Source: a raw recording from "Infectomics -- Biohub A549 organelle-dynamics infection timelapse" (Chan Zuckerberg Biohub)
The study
Live A549 human lung adenocarcinoma cells carrying fluorescent reporters are imaged over time on Mantis, a correlative label-free and light-sheet microscope. With this marker, the archive filmed 45 fields with dengue virus (MOI 5) and 9 uninfected fields.

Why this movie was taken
It is one dengue field of a systematic collection on organelle dynamics during infection, not chosen for what it shows. Left panel, fluorescence: green is G3BP1, a cytosolic protein that gathers in stress granules; magenta is pAL40, a viral infection reporter. The record does not describe its design; from general knowledge, flavivirus sensors of this kind are anchored in the endoplasmic reticulum and move into the nucleus once cut by the viral protease. Right panel: label-free phase of the same field, one plane. 67 frames, 30 min apart, from 5 to 38 h after infection (taking the archive's 'hours post perturbation' as the first frame); 0.227 µm per pixel. Frame 42 is empty and shown black. Fluorescence is a projection that may not span the full cell depth, with gamma 0.7; the brightest parts can saturate. Bleaching, drift and focus are uncorrected.

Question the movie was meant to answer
Do the distributions of G3BP1 and the infection reporter, and the cells' appearance, change over this period, and if so when and in which cells?

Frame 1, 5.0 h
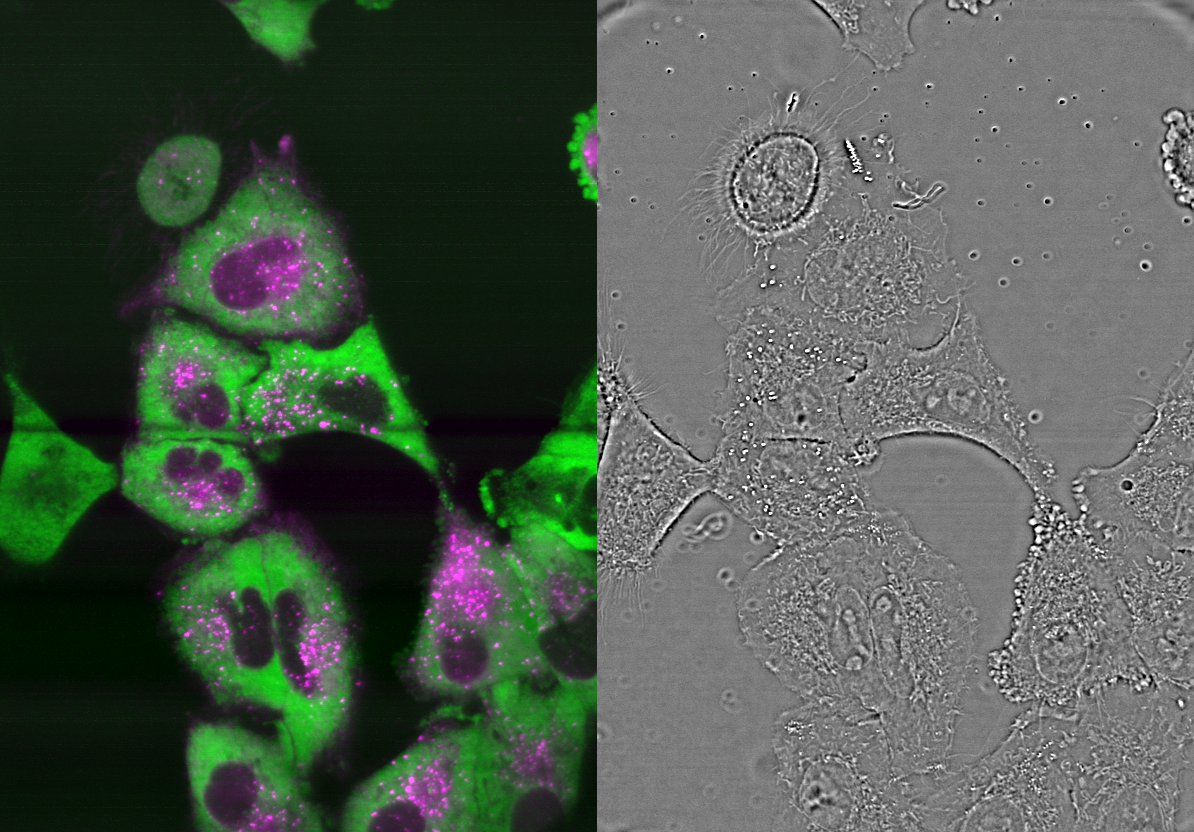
These A549 lung epithelial cells have been exposed to dengue virus for about five hours. In other work, the virus enters by endocytosis and its RNA is translated at the endoplasmic reticulum, where the viral NS2B-NS3 protease forms and membranes are remodelled for replication. G3BP1 binds RNA and, when translation initiation stalls, condenses with untranslated mRNA into stress granules; flaviviruses often blunt this response. The movie therefore asks whether G3BP1 condenses, and whether pAL40 moves into nuclei, as expected if protease cuts it.

Neither response is evident yet. G3BP1 fills the cytoplasm evenly and is excluded from nuclei, without clear granules, so most cells are probably still translating. pAL40 sits mainly in puncta clustered beside the nuclei, over a weak haze that is about as strong in nuclei as in cytoplasm. The puncta may be reporter held in endosomes, lysosomes or Golgi; uninfected fields show them too, so they are not a sign of infection. Cells such as the one at the left edge show almost no reporter, so expression varies and a dark nucleus need not mean an uninfected cell.

The culture is mostly spread and attached. One rounded cell, anchored by retraction fibres and with G3BP1 throughout, is probably in mitosis; a closely apposed pair with parallel nuclei may be recent daughters. One cell has a lobed or multiple nucleus, and a few cells on the right have blebbed margins; uninfected fields contain both, so neither points to the virus.

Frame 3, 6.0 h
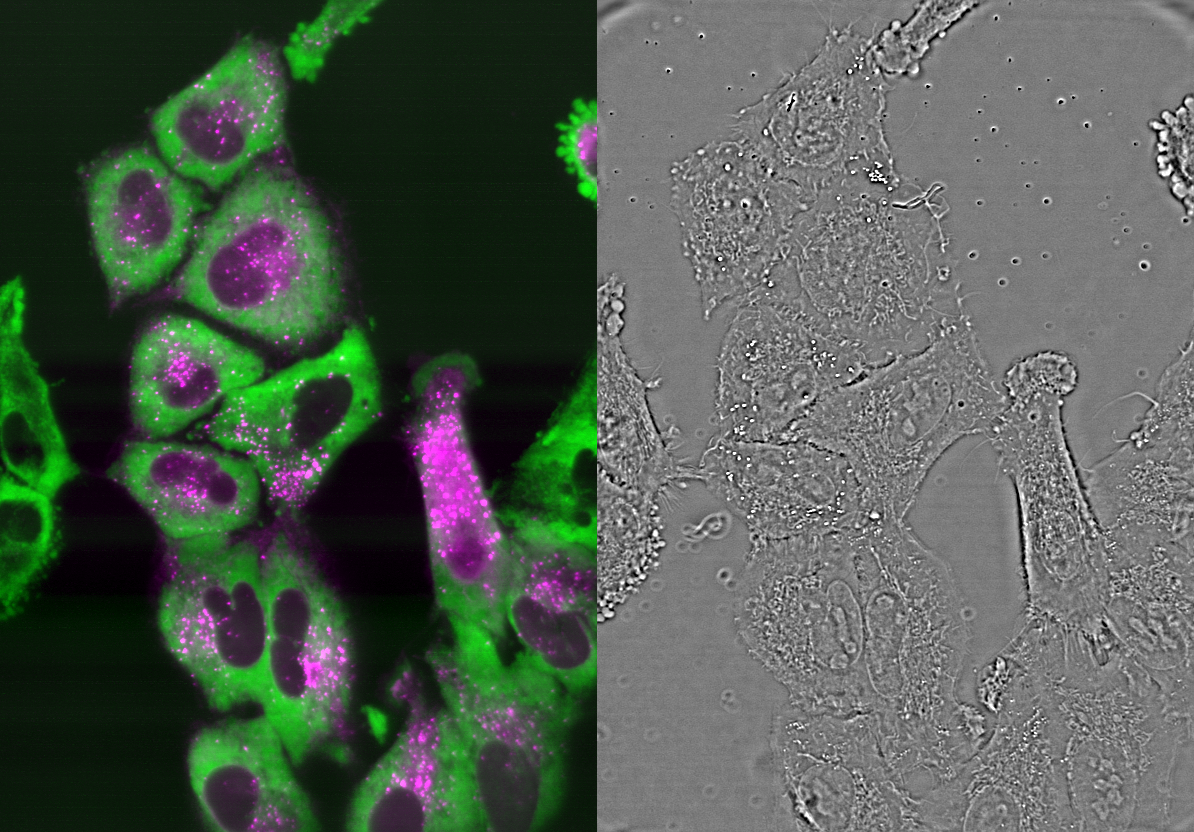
The culture is still cycling and moving, with no visible antiviral response. The rounded cell was in mitosis: within half an hour two daughters replace it, and their nuclei again exclude G3BP1, as expected once envelopes re-form. Their margins are blebbed at first, then smoother and flatter by 6 h as the cortex relaxes and they re-adhere. The cell at the left edge also gives way to two smaller cells; its earlier lack of a dark nucleus suggests it too was in mitosis, so dengue has not stopped division in these cells.

The blebbed cell beside the gap pulls itself into a narrow column with a blebby front and fibres at its rear. Its margin therefore probably reflects contractile migration. Its pAL40 puncta look denser, probably partly because a narrower, thicker cell packs them together.

G3BP1 remains diffuse, and pAL40 shows no convincing nuclear gain, so neither granule assembly nor reporter cleavage is evident.

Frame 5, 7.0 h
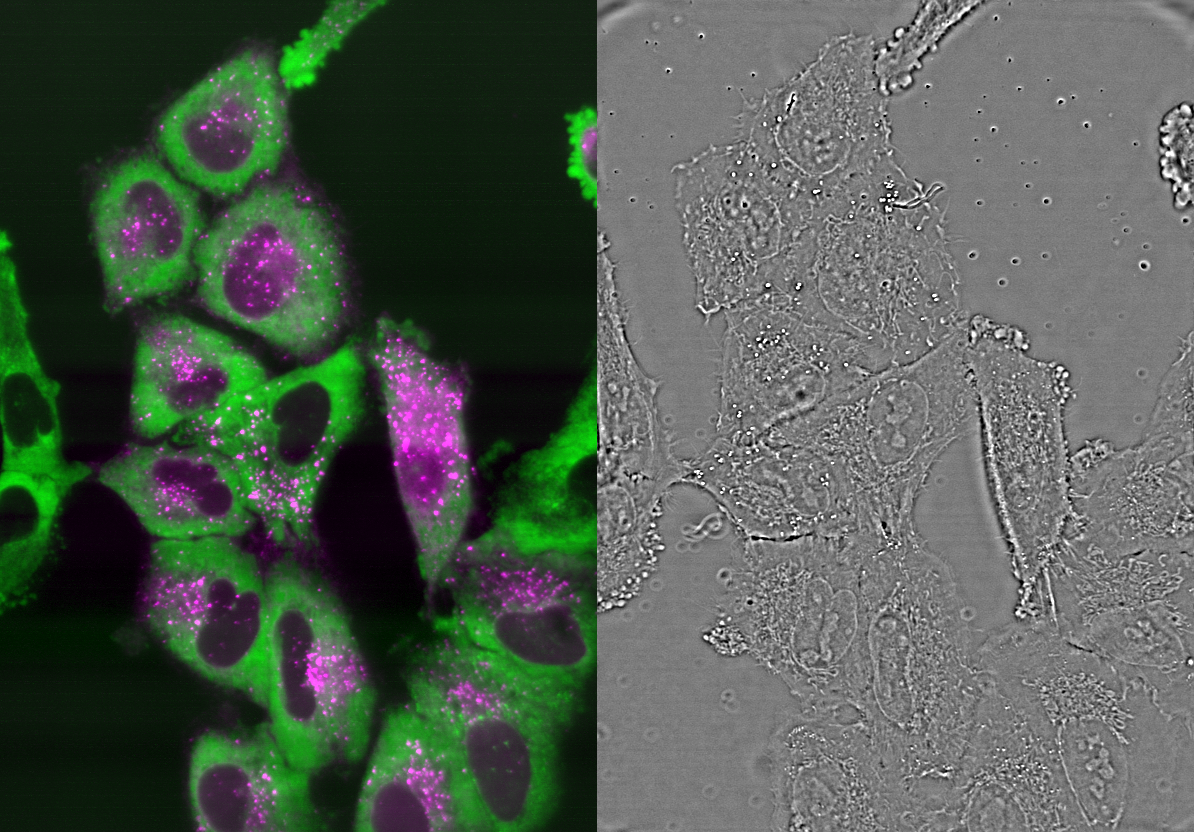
The cell crossing the gap completes a contractile migration cycle. It releases its broad rear attachment to the neighbouring sheet, advances toward the island of cells opposite, then widens with a tapering tail still reaching back. Its front keeps blebbing, consistent with pressure-driven protrusion combined with actomyosin pulling at the rear, and cells behind it spread into some of the space it leaves. As it broadens, its pAL40 puncta separate, supporting the idea that their earlier density came largely from packing. Haze remains over its nucleus, but it was already there at 6 h and may come from reporter above or below the nucleus in the projection, so it is not evidence of cleavage.

In the wedge-shaped cell on the facing edge of the island, clustered puncta disperse along the cytoplasm while its nucleus stays nearly free of reporter. That redistribution suggests mobile vesicles, probably endolysosomal, rather than fixed viral replication sites. G3BP1 stays diffuse throughout, so there is still no sign of stress-granule assembly.

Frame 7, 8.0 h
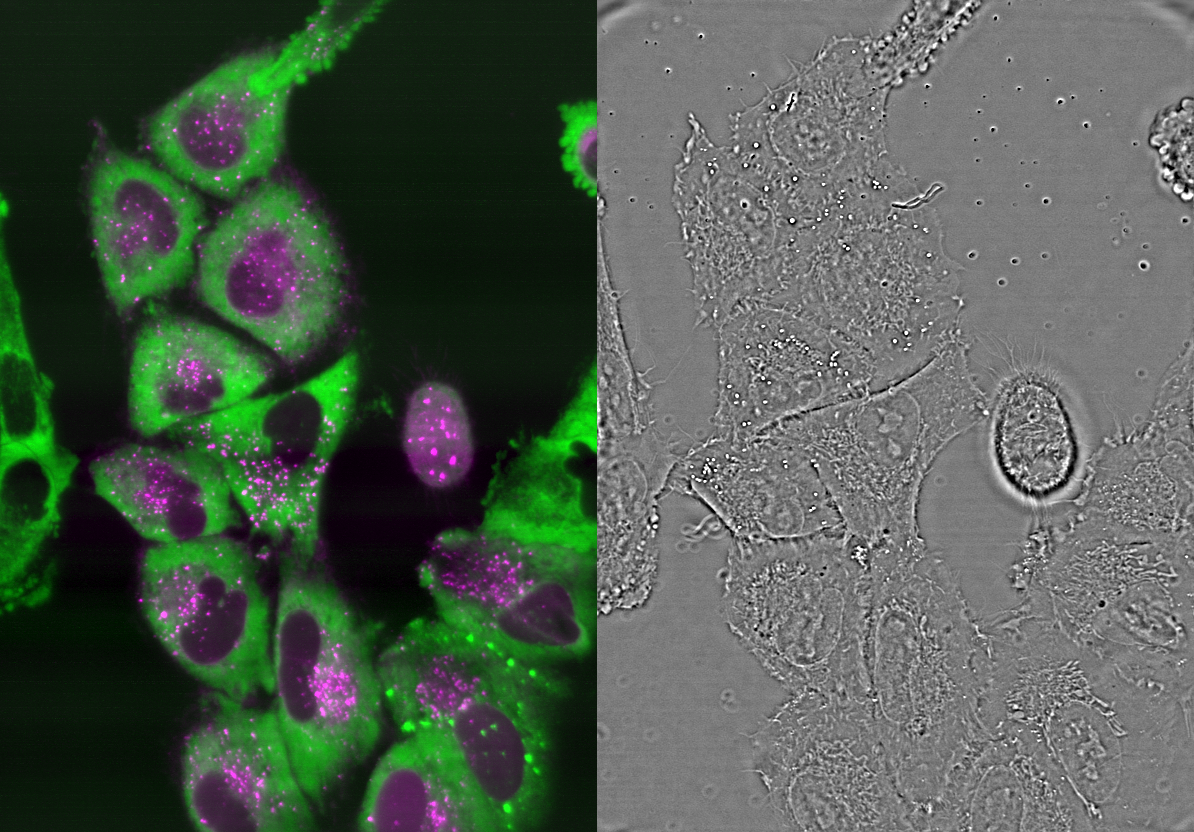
One cell in the lower-right group now condenses G3BP1 into stress granules, the first clear response of this kind. Its cytoplasm was diffuse at 7 h; bright foci appear by 7.5 h and persist at 8 h, scattered toward the margin, with finer ones over the nucleus. Stalled initiation probably releases mRNA from ribosomes, and G3BP1 condenses with it. Viral double-stranded RNA activating PKR could cause this, but so could unrelated stress. Its neighbours stay diffuse, so the trigger acts within this cell.

The first reporter response begins next to it. In the neighbour at the lower edge, diffuse pAL40 was weaker in the nucleus than in the cytoplasm at 7 h and is stronger there by 8 h, without division or nuclear shrinkage. That is what protease cutting the reporter free for nuclear import would produce; in other work with such a sensor, dengue-infected cells begin this shift at about 8 h (PMC9640912). The granule-bearing cell's nucleus gains only slightly, so granules and reporter release start in different cells.

The gap-crossing cell withdraws its tail and rounds into a smooth oval held by retraction fibres. G3BP1 no longer outlines a nucleus, suggesting mitotic entry, though no division is visible yet. Some of its earlier retraction may therefore have been pre-mitotic rounding. Its pAL40 puncta become fewer and larger, perhaps through clustering as the cell thickens.

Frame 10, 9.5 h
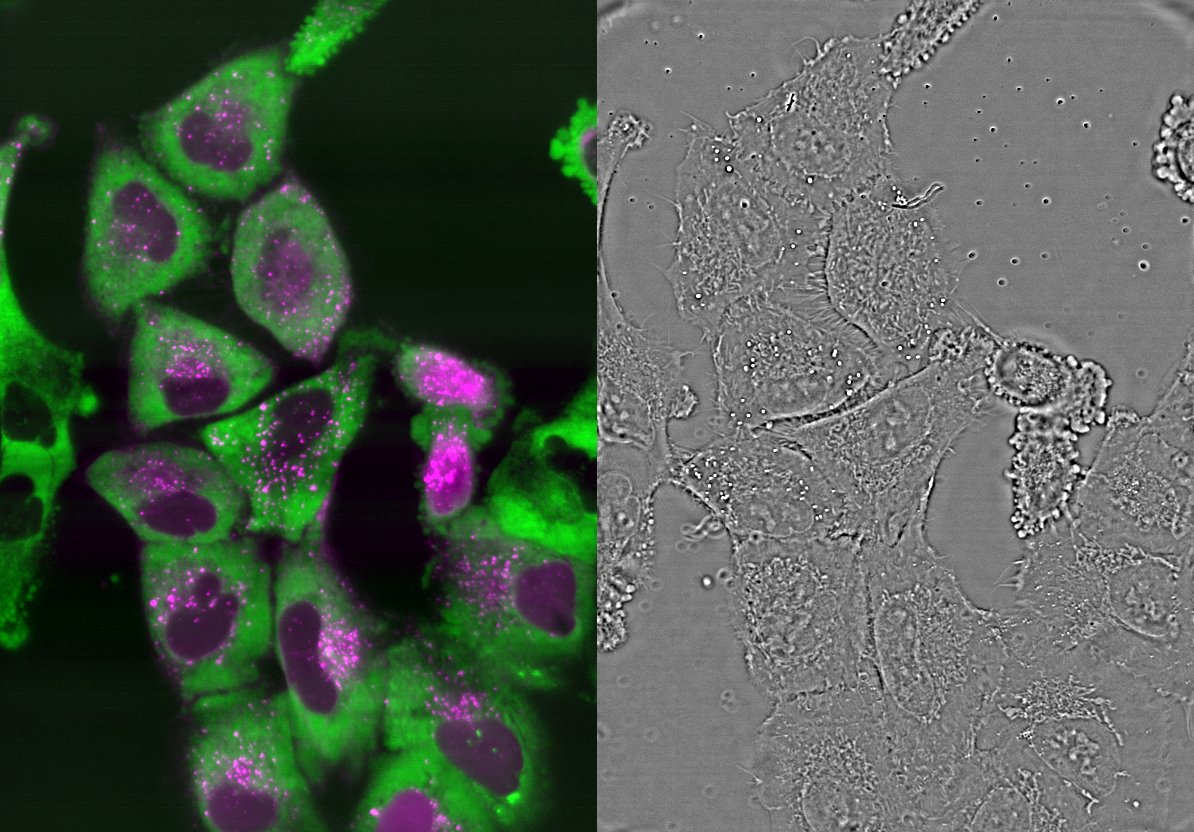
The stress-granule response in the lower-right cell is reversing. Its G3BP1 foci thin out from 8.5 h, and by 9.5 h most are gone except for a few near the margin and over the nucleus, while the cytoplasm is diffuse again. Granule mRNA has probably returned to translation as the stress signal eased, for example through eIF2α dephosphorylation. In hepatitis C infection, granules cycle as GADD34 reverses that phosphorylation (PMC4996823), but one episode here cannot separate viral sensing from passing stress. Neighbouring cells remain diffuse.

Reporter release meanwhile advances in this group. The lower-edge neighbour's nuclear pAL40 now stands about fourfold above its thinning cytoplasmic haze, and the granule-bearing cell's nucleus has risen more modestly, to two or three times its cytoplasm. Most nuclei elsewhere are still near parity, so cleavage, if this is the cause, is starting cell by cell.

The rounded cell was indeed in mitosis: by 8.5 h it has divided into two daughters, which bleb strongly and come back into contact by 9.5 h. Their pAL40 looks dense and bright, but these compact, thick cells pack reporter together and obscure their nuclei, so this is not evidence of cleavage.

A large cell in the upper sheet contracts, leaving retraction fibres, with a blurrier nuclear outline in G3BP1. It may be preparing to divide.

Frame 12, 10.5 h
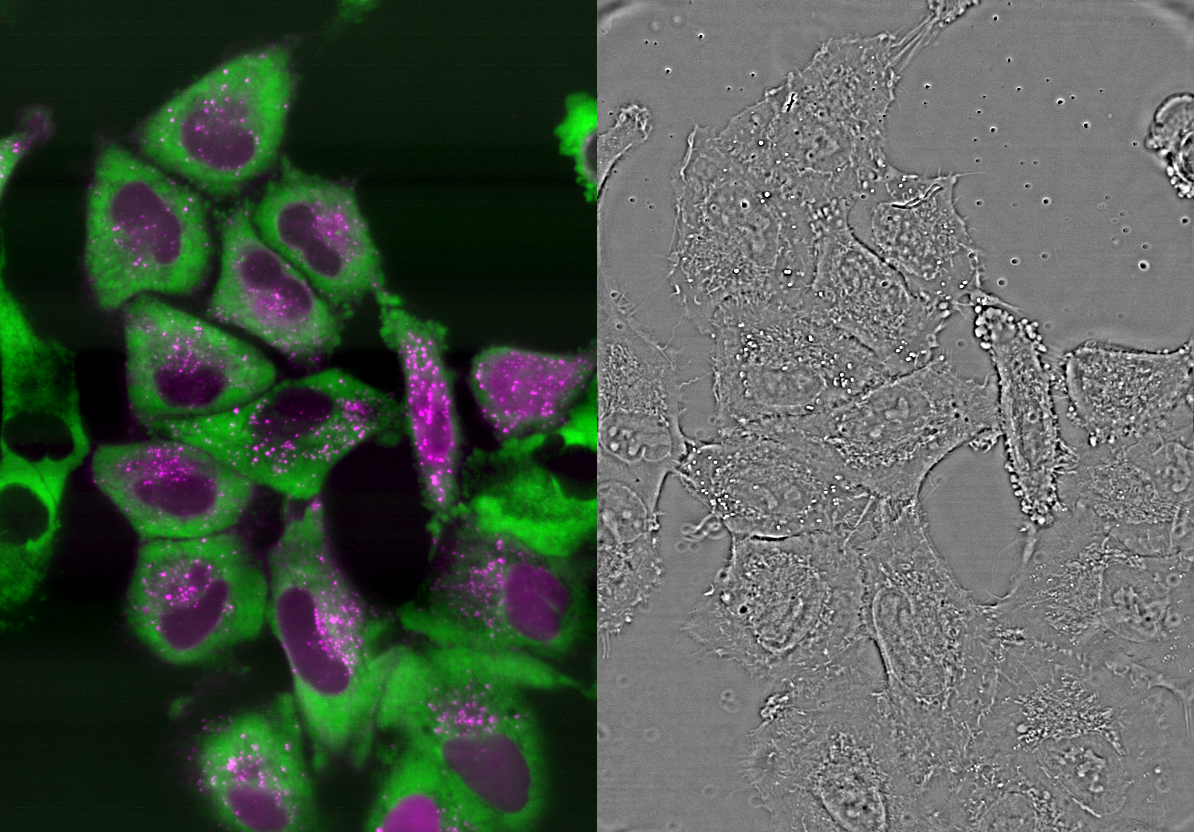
The large cell in the upper sheet was indeed preparing to divide: by 10 h it has become two rounded daughters, and by 10.5 h both have flattened back among their neighbours, with G3BP1 again excluded from re-formed nuclei. Dengue exposure has still not stopped mitosis or rapid re-adhesion here. pAL40 puncta gather beside or over the new nuclei, probably as vesicles regroup around the centrosome and Golgi.

The earlier daughters from the gap separate. One pulls out a long tail at 10 h, releases it, and moves away toward the right; its sister stretches into a blebbing spindle. Their dense pAL40 resolves into separate puncta as they spread, which supports packing rather than cleavage, although the haze over their nuclei remains ambiguous.

The last G3BP1 foci in the lower-right cell are gone, completing recovery. The reporter response in that group continues: the lower-edge neighbour's nucleus is now about eight times brighter than its cytoplasm, the cell at the group's upper side has begun to load its nucleus since 9.5 h, and the recovered granule-bearing cell stands near threefold. Nuclei in the upper sheet lag behind. Falling cytoplasmic haze as the nuclei brighten fits relocation of reporter released from membranes, rather than new expression alone.

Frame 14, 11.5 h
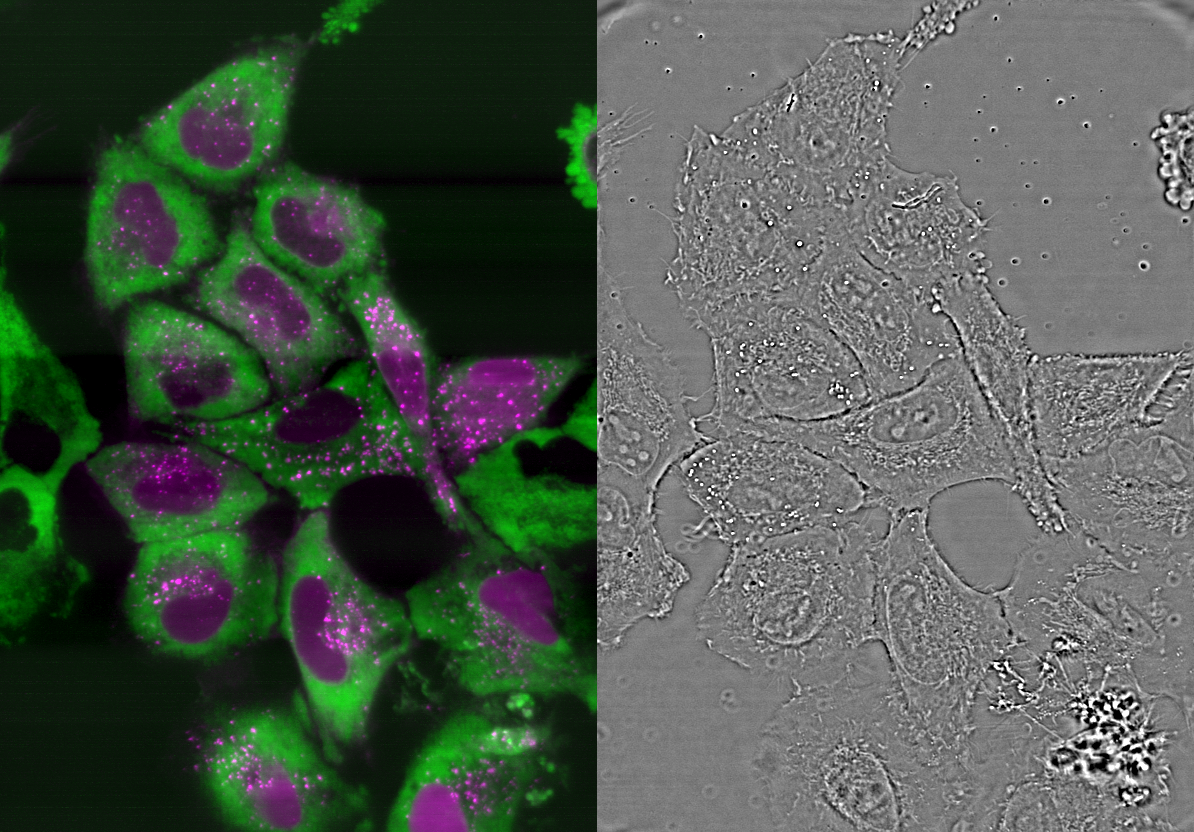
The cell that formed and cleared stress granules dies abruptly, probably by apoptosis. At 10.5 h it is flat, with an intact nucleus and diffuse G3BP1; by 11 h it has collapsed into a cluster of refractile blebs and fragments, with scraps of G3BP1 and pAL40 left along its former footprint. Such fast contraction and blebbing fits caspase-driven activation of actomyosin. Death therefore followed granule dissolution by little more than an hour, so the apparent return to translation did not rescue the cell. Its nuclear pAL40 had risen, which is consistent with infection, but less than in its surviving lower-edge neighbour, so reporter release alone does not predict death and viral killing remains unproven.

The gap daughters flatten and stop most of their blebbing, and distinct nuclei emerge with diffuse pAL40. Some of their haze is therefore probably nuclear, not just overlying vesicles as I suggested; reporter trapped during mitosis could explain it as well as cleavage.

In the wedge-shaped cell, puncta line up in rows along the gap, probably on microtubules. Surviving cells keep G3BP1 diffuse, while nuclear pAL40 keeps climbing in the remaining lower-right cells.

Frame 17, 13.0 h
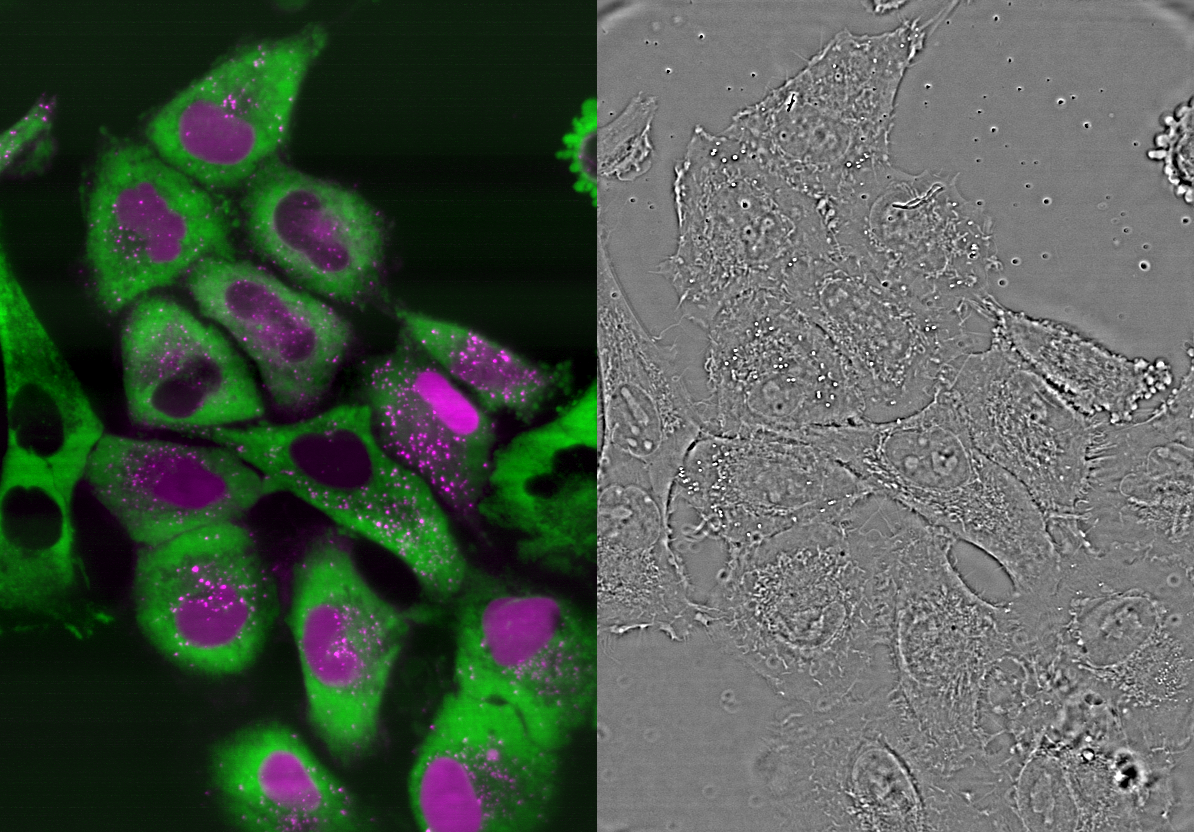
The reporter response now spreads through much of the field. Between 10.5 and 13 h diffuse pAL40 rises in nuclei and drains from cytoplasm in the cells below the gap, in two cells at the outer side of the upper sheet, in the wedge-shaped cell's left-hand neighbour and along the lower edge; across the field the typical nucleus goes from about 1.3 to about 2.7 times its cytoplasm. Uninfected fields at this time stay below parity, so expression, bleaching or time in culture does not explain it. Viral protease freeing the reporter for import is the likeliest cause, and the timing resembles that in other dengue-infected reporter cells (PMC9640912).

One daughter of the gap cell responds most strongly: its nucleus rises steeply from 12 h and by 13 h is the brightest in view. A gain more than four hours after division weakens my idea of reporter trapped at mitosis. Puncta persist, and G3BP1 stays diffuse without granules. Its sister retracts its tail and migrates along the outer margin behind a blebbing front, without matching gain; shared ancestry has not given a synchronous response.

The two daughters in the upper sheet stay low. The wedge-shaped cell spreads across much of the gap; its diffuse pAL40 is so faint that its dim nucleus, already above its cytoplasm, says little about protease. The dead cell's remnants dwindle as neighbours occupy its footprint.

